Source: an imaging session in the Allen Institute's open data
# A motor cortex neuron that was easy to start and hard to stop

A mouse could earn water by making one neuron in its motor cortex fire. The neuron met that demand from the first trial, typically bringing the water spout within reach in one second, and it succeeded 94 times in a row. Its difficulty lay in a second rule: no new trial could begin until it fell quiet. The neuron spent 100 seconds of the session moving the spout and 404 seconds holding up the next trial, nearly all of it in 30 stalls.

Whether it fired depended closely on whether the mouse was drinking. It burst when the spout was taken away, faded during drinking, and often came back about a second after the tongue stopped. Four other cells filled the interval in a fixed order, while most of the remainder were quieter than at rest. When the task was over, the neuron produced no detectable burst in nearly nine minutes of recording.

## The circuit and the task

The cells lie 125 µm below the surface of primary motor cortex, in upper layer 2/3, in a head-fixed, five-month-old female mouse. They are excitatory neurons carrying the calcium indicator GCaMP6s, which brightens when a cell fires and fades over a second or more. Sizes below are percentages above resting brightness, and a "burst" is a sharp rise that presumably reflects several spikes. Cells in this layer are known to combine input from sensory cortex and thalamus and to excite the deeper neurons that send commands out of the cortex.

The experimenter picked 23 cells in a field 0.8 mm across and coupled one, the conditioned neuron, to a motorised spout. Each trial began with the spout withdrawing 7 mm, followed 0.18 s later by a tone. The brighter the neuron, the faster the spout came back, with a lag of about 0.1 s. If it arrived within ten seconds, a lick released water. About two seconds later came a light period, lasting one second plus a fifth of the previous trial's wait; imaging continued, so this was probably a visual flash rather than stimulation of the cortex. The apparatus then waited for the neuron to stay below its threshold, roughly 25% above resting brightness, for half a second, and began again.

The cells were imaged for four minutes of rest, about twenty minutes of task, and more than an hour afterwards, in rest periods that included light flashes. Task numbers refer to the first 93 trials unless stated. The mouse licked ahead of the water from the start and was probably experienced, although its training history is not recorded here.

In published work with this task, mice raise the conditioned neuron's activity and their success rate over tens of trials (Daie and colleagues, 2026, bioRxiv preprint). That study chose neurons with weak responses at trial start, so that there was something to learn. This session shows what happens when the neuron already has a strong one.

## 1. The neuron responds to the spout leaving, before the tone

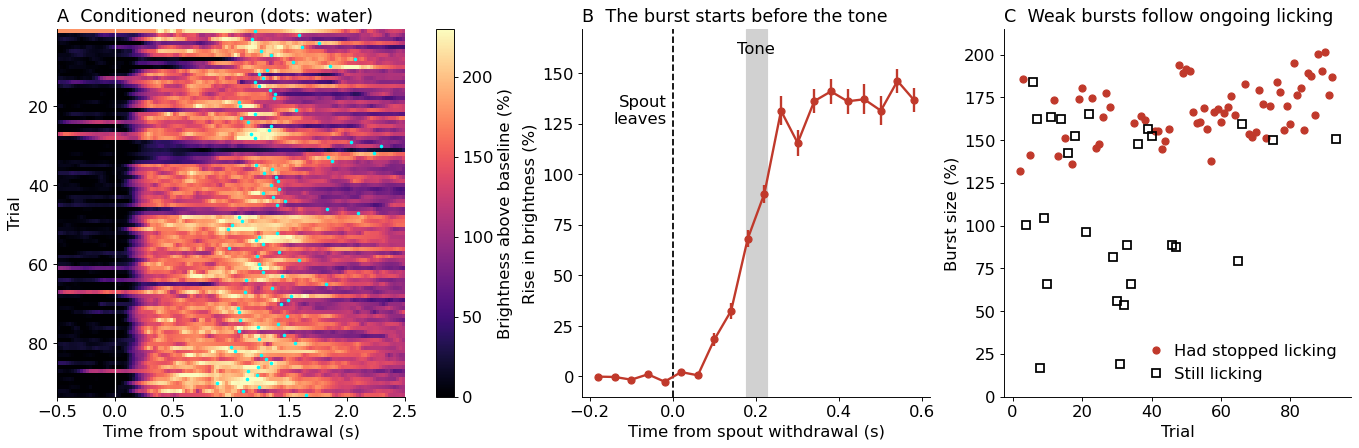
The conditioned neuron began to brighten about 0.10 s after the spout started to withdraw (panels A and B). That is ahead of the tone, even allowing a whole imaging frame of timing error. It responded within about half a second on 88 of 92 withdrawals, typically peaked at about 180%, and stayed bright until the water came. Its latency hardly changed over the session.

This timing made the trials fast. The spout arrived within 1.5 s of the tone on 88% of trials. The same neuron's task activity, replayed from randomly chosen quiet moments, would have managed that 13% of the time, and its earlier resting activity less than 1% of the time.

An interruption gave one further test. Near the end, the imaging signal vanished for 88 s, the spout stayed out of reach, and six trials failed. On the first trial after the signal returned, the tone sounded without the spout having been at the mouth. The neuron reached only 23%, and it did not burst for another seven seconds. That burst earned water, and the next two withdrawals evoked responses of 222% and 194%. This is a single observation, and six failures may also have discouraged the mouse. On the session's very first trial, moreover, the neuron was active without a full withdrawal.

The likely trigger is the touch or sound of the departing spout. Whisker sensory cortex is known to excite some layer 2/3 cells in the whisker region of motor cortex at short latency (Sreenivasan and colleagues, 2016, Neuron), and a similar route could serve here.

## 2. A movement accompanies the burst, but the neuron can fire without it

After a withdrawal the brain shifted in the imaging plane, by about 2.5 µm at the peak. Otherwise silent cells dimmed or brightened by up to 18%, starting within a tenth of a second and recovering around the time of the water. The mouse was probably bracing or changing posture. On trials when the neuron responded weakly, this disturbance was less than half its usual size, although the spout withdrew in the same way.

The shift cannot account optically for a burst ten times larger than its effect on any silent cell. Nor does the neuron simply report this movement. Its bursts between trials began, on average, with only a twitch, about 30% of the usual disturbance and over in a third of a second. Its bursts before the task came with none that could be detected. In one later rest period, however, bursts and brain shifts did tend to coincide.

The neuron therefore probably belongs to a movement that the mouse makes when the spout leaves, either a natural orienting reaction or a habit from earlier training. It might also follow small movements of the whiskers or paws that do not displace the brain. Nothing here shows that the mouse controlled it in isolation.

## 3. During drinking the neuron is hard to excite

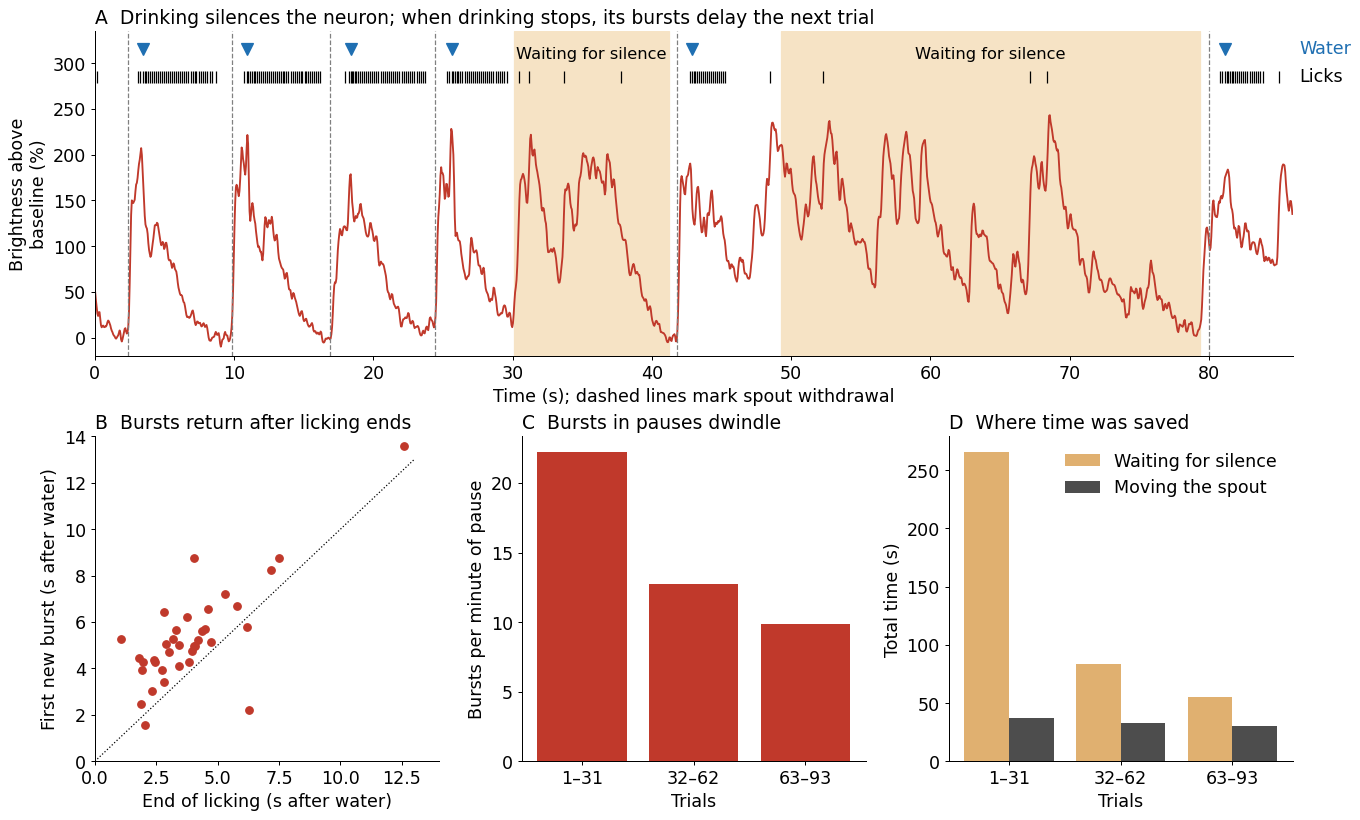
After the water arrived, the neuron sometimes gave a small second burst at one to one and a half seconds, then faded for as long as the licking lasted (panel A of this figure). Between 3 and 5.3 s after the water, it produced no bursts in a total of 110 s when the mouse was still licking. In 103 s from the same window when licking had ended, it produced 24. Time since reward therefore does not explain the silence, and the contrast held both during and after the light. When the neuron resumed before the next trial, it did so after the end of licking in 33 of 36 cases, with a median delay of 1.2 s (panel B).

The response to withdrawal was also blunted during drinking, as panel C of the first figure shows. On 27 trials the mouse was still licking in the last second before the spout left. The burst then averaged 113%, against 168% on the other 65, and the spout needed 1.29 s instead of 0.92 s. All 14 distinctly weak bursts fell among those 27 trials. The difference held in both halves of the session and among trials equally close to the previous reward, which argues against simple fatigue of the cell.

The block was incomplete, since 13 of the 27 responses were about normal. Brief bouts of dry licking between trials did not suppress the neuron either. What matters seems to be the state of sustained drinking. Local inhibition recruited by drinking-related cells could produce this. So could competition elsewhere in the brain between drinking and orienting, which would remove the neuron's input. The smaller brain shift on weak trials somewhat favours the second account.

## 4. Most of the improvement came from losing the longest stalls

The reward rate doubled, from 3.5 per minute in the first third of trials to 6.9 in the last. The last 31 trials took 263 s less than the first 31. Faster spout travel saved only 7 s of that, and shorter waits for silence saved 211 s (panel D of the second figure). The other 45 s came from the light periods, which shortened automatically with the waits.

The median wait did not change, at half a second in both thirds. Stalls longer than two seconds persisted, with 13 in the first third and 8 in the last, but their median length fell from 10.6 to 4.9 s. Two early stalls, of 80 and 42 s, account for more than half of the waiting saved. About a third of all waiting came after the neuron's last burst, while the slow indicator faded.

In the pauses after licking, the neuron's bursts fell from 22 per minute to 13 and then 10 across the three thirds (panel C). It restarted in about 11 pauses in each third, but it stopped sooner, typically after eight bursts early in the session and after one late.

The trial burst did grow, from an average of 134% in the first half to 169% in the second, which resembles the published learning effect. About half of that trend is accounted for by licking. Drinking bouts shortened from 4.8 to 3.7 s between the first and last thirds, and the withdrawal caught the mouse still licking on 23 trials in the first half but only 4 in the second. On trials free of that overlap the burst still grew, from about 155% to 180% (red dots in the first figure), yet median spout travel was 0.91 s in both the first and last thirds. The growth may not be specific to conditioning, since peak brightness rose similarly in four other task cells that controlled nothing.

The neuron thus became more confined to the moment when firing paid. The silence rule may have taught this, since stray bursts postponed water. A mouse growing less thirsty and less restless could show the same change, and the shortening bouts fit that reading. One session cannot separate the two.

## 5. Four other cells divide up the act of drinking

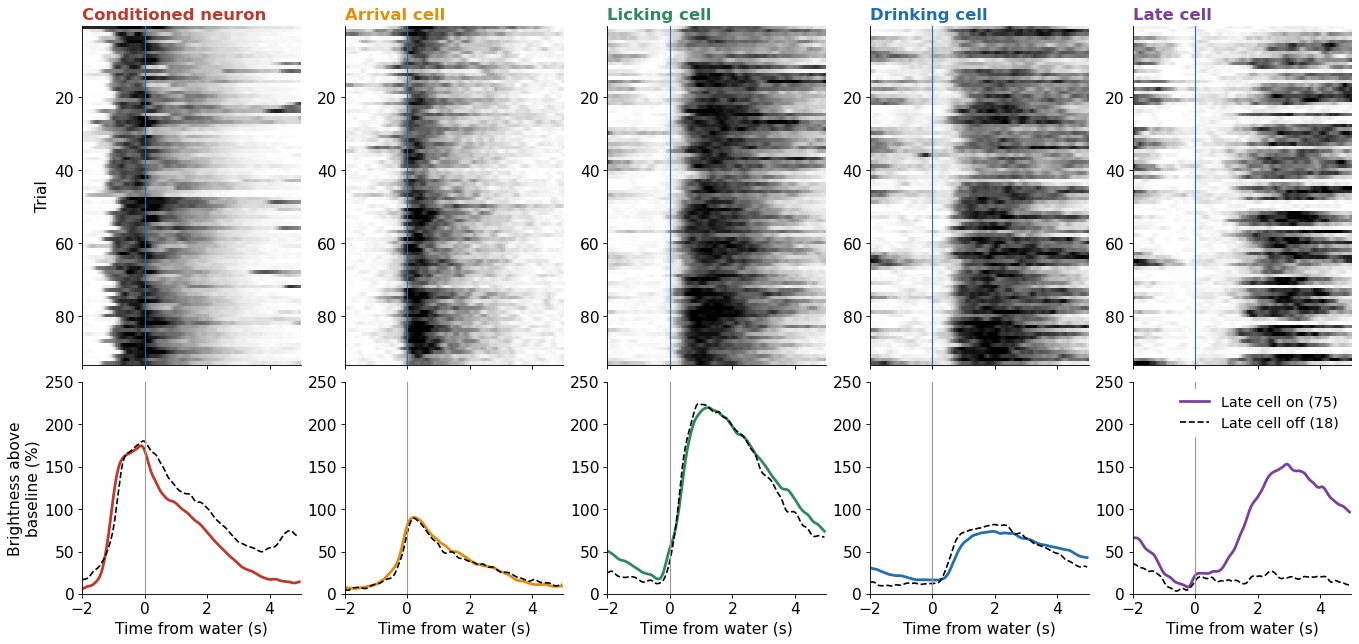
Four other cells responded strongly on most or all trials, and they are named here for their timing. The conditioned neuron reached half its peak 1.0 s before the water. An arrival cell followed at 0.15 s before the water, shortly after the first anticipatory licks. A licking cell came 0.4 s after the water, a drinking cell at 0.75 s, and a late cell at 1.65 s, still ahead of the light. The first four kept this order on 91 of 93 trials. All five kept it on 71 of the 75 trials in which the late cell took part.

The sequence was tied to behaviour. When the spout arrived late, the four cells were delayed with it, so they were not running on a clock started by the withdrawal. The conditioned neuron also burst many times between trials without setting off the full sequence.

Fifteen bouts of dry licking, with the spout in reach but no new water, split the group. Most came in the first five minutes, and they held about 5 licks in two seconds, against 14 in rewarded bouts. The arrival and licking cells responded in proportion, at roughly 40% of their usual size. The drinking cell averaged a tenth of its usual response, indistinguishable from zero, and the late cell gave nothing.

The earlier pair probably follows tongue and jaw movement. The later pair needs something more, perhaps water in the mouth, swallowing, or a long unbroken rhythm of licking. Since the mouse licked at a nearly steady 6.7 times a second while these cells came on one after another, they carry information about the stage of a drink that lick rate alone does not.

## 6. The late cell marks whether a drink will be prolonged

The late cell behaved almost like a switch. It rose to about 150% on 75 trials and stayed near baseline on 18, which appear as white stripes in the figure. Water delivery was the same on both kinds of trial, and the arrival, licking and drinking cells responded about equally.

Lick rate was also the same for the first 1.8 s. After that the trials diverged. With the late cell on, licking lasted a median of 4.5 s; with it off, 2.4 s. The conditioned neuron stalled the next trial for more than two seconds after 78% of the off trials and only 21% of the on trials. But it was already about 30 percentage points brighter on off trials in the first second after the water, before the late cell would have come on (dashed line). Both cells may therefore follow a state that is set earlier.

Licking could continue without the late cell, because seven off trials had bouts longer than 2.5 s. The tongue also stayed on the spout slightly longer with each lick when the cell was on, 68 against 59 ms late in the bout. A reasonable guess is that it marks a settled mode of drinking, the same mode in which the conditioned neuron is quiet.

## 7. The task changes which cells are active

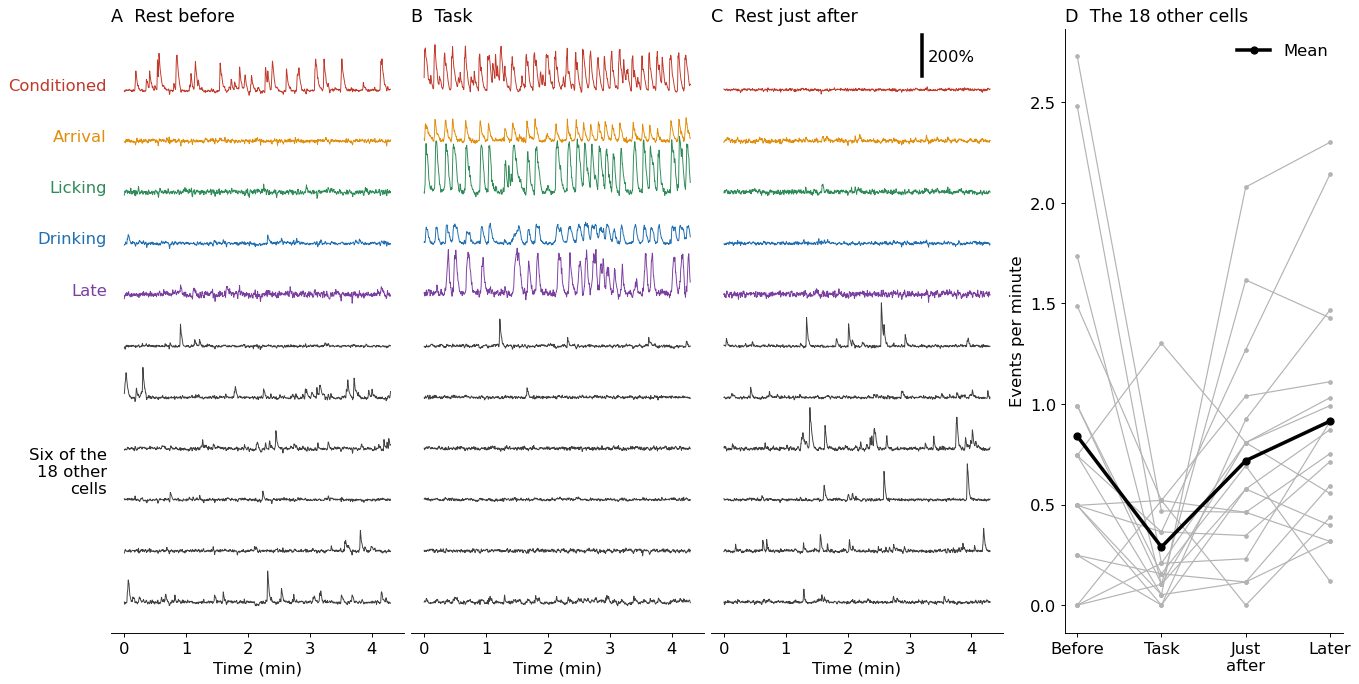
The four cells tied to licking and drinking were nearly silent outside the task. Each spent 17–52% of the task more than 50% above baseline, but less than 1% of 38 minutes of rest.

The other 18 cells, as a group, did the opposite. At rest they fired sparse, isolated events, typically 49% in size and about a second wide, with one in ten exceeding about 115%. Their rate averaged 0.84 per cell per minute before the task, fell to 0.29 during it, and recovered to 0.72 just after and 0.91 later (panel D). Fifteen of the 18 were less active during the task than in the rest that followed it. The events that remained were of normal size, at 52%.

The recovery rules out fading of the indicator. Movement is unlikely to have hidden the events, because the rate was just as low, 0.22 per minute, in the pauses between drinking and the next trial. The suppression seems to belong to the whole engaged state.

There is a precedent on a shorter time scale. In whisker motor cortex, about half of layer 2/3 neurons reduce their firing as whisking begins and very few increase it (Sreenivasan and colleagues, 2016). Stronger inhibition during engagement could leave only the most strongly driven cells firing. Alternatively, arousal may remove the slow network fluctuations that drive occasional bursts at rest.

## 8. After the task, the conditioned neuron falls silent

Before the task the conditioned neuron burst 5.7 times a minute, and during it about 16 times. In a recording that began a minute and a half after the last trial, it gave no burst in 8.7 minutes (panel C of the last figure shows half of this period). Over the following hour it recovered only to about 1.5 a minute.

The cell had not drifted out of view. Its baseline brightness during the silence was within 2% of that in a later period when it fired clearly under similar flashes, and the 18 sparse cells were active around it. Nearly a hundred rewarded bursts thus left no lasting rise in its spontaneous firing.

Heavy use might have lowered its excitability, although it was still bursting at full size on the final trials. The simpler guess is that it fires when the mouse is seeking the spout. That drive would be moderate before the task, strong when the spout is pulled away, suspended during drinking, and weak once the mouse has drunk and the trials have ended.

## What remains open

These are 23 hand-picked cells in one mouse, so five task cells out of 23 is no estimate for the layer. Their signals include some light from surrounding tissue, and the small trial-locked changes in the 18 sparse cells cannot be separated from brain motion. No pupil measurements or video were available, which leaves arousal and posture as inferences.

Three of the later rest periods included pulses of blue light at increasing power, during which imaging was blanked. One to two seconds afterwards, average brightness was within about 1% of its later level. The mouse had received brain injections of unrecorded content, and slower effects of light on resting activity cannot be excluded.

The session suggests that a neuron coupled to a machine stays tied to the animal's behaviour. This one already fired when the spout left and fell quiet during drinking, and its firing once drinking ended largely set how quickly the mouse could earn water.

